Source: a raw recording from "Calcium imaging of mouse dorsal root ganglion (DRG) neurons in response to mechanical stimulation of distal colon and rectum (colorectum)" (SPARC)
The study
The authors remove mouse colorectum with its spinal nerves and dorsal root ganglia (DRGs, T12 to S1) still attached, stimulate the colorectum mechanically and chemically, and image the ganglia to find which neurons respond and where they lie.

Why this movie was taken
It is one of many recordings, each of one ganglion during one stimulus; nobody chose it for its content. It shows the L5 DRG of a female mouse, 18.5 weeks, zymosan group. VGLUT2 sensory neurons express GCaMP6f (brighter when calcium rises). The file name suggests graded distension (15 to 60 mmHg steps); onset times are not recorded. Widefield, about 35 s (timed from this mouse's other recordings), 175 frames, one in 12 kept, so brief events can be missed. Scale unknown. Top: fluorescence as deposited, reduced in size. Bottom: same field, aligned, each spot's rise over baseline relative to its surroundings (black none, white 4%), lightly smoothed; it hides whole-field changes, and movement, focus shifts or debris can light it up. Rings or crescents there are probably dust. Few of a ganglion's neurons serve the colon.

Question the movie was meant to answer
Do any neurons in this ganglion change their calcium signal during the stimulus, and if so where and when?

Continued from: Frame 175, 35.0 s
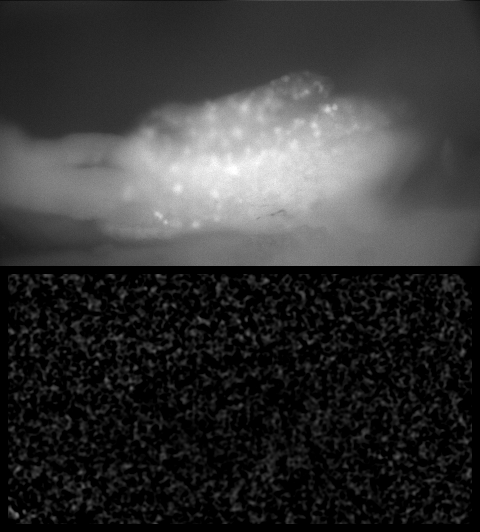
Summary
The L5 ganglion holds sensory cell bodies whose axons link the periphery to the spinal cord. Stretch-driven spikes that invade a soma should admit calcium and make GCaMP6f brighten as a filled spot, then fade over a second or so. Two neurons probably did this in 35 s.

A small soma between two brighter cells, on the flank away from the upper margin, rose by about 1.5% within 0.2 s at 1.2 s and again at 30.4 s, fading in one to two seconds the first time and in under a second the second. A mid-ganglion soma was lit from the start, faded out by about 17.5 s, rose by about 1% at 18.3 to 18.5 s, stayed up to about 21 s and declined by 24 s. It ended nearly 3% dimmer than it began. Comparing frames with the same alignment removes displacement as the cause.

The remaining patches, streaks and arcs are opposite rims of rings that switch sides as the frame alignment changes, near 7, 11.7, 13.3, 18.2, 19.9, 24.7, 26.4 and 31.3 s. The same rings lie in the same places in this mouse's recording from another focal depth, so they are dust. The flattened patches were present from the first second, not only from 11.7 s. The candidate's neighbour follows these shifts and is not a neuron candidate.

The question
Yes, in part: two neurons probably changed their calcium. The small one fired briefly at 1.2 and 30.4 s. Its frames convince me because both rises fill the same spot while alignment is steady, and the same site gives stronger, repeated transients in this ganglion's mucosal-shear recording (Lyr1). The mid-ganglion one rose at about 18.3 s and fell back over 21 to 24 s, when alignment did not change. A third spot near the far end rose by about 0.5% from 27 to 31 s and is doubtful.

None can be tied to a distension step. In a similar preparation pressure rose in 5 s steps (PMC6513768); if that holds here, the whole staircase would last about 20 s, so the small neuron's two discharges, 29 s apart, would not both fall within it. Weak, deep or brief firing could be missed, and the map hides ganglion-wide changes.

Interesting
1. The small neuron fires in two recordings of this ganglion under different stimuli, which suggests spontaneous activity as much as a colonic response. In another study about 5% of unstimulated DRG neurons showed spontaneous fluctuations (PMC5898788). I am fairly sure it is a neuron, unsure of the cause. Record it before, during and after distension with pressure logged.

2. The mid-ganglion neuron's calcium drifts down for many seconds, with one slow rise. Slow clearance after earlier activity and waning low-rate firing both fit; local focus change is less likely because neighbours stay steady. Confidence is good that the change is local, low for its origin. Extract full-rate traces to look for single-spike steps.

3. A soma that responds by several per cent in this ganglion's other distension recording (Lyr1) and in its shear recording at this depth (Lyr2) stays flat here, within about 0.6%. Its silence therefore looks genuine rather than a failure of the indicator, and may mean that pressure was not applied effectively or that the cell was resting. Repeat the distension with timing recorded.

4. The image shifted at irregular intervals. Colonic contraction is a weak explanation if nifedipine was in the bath, as in that similar preparation (PMC6513768); bath flow, handling or distension tugging the nerves are likelier. Track raw motion alongside pressure.

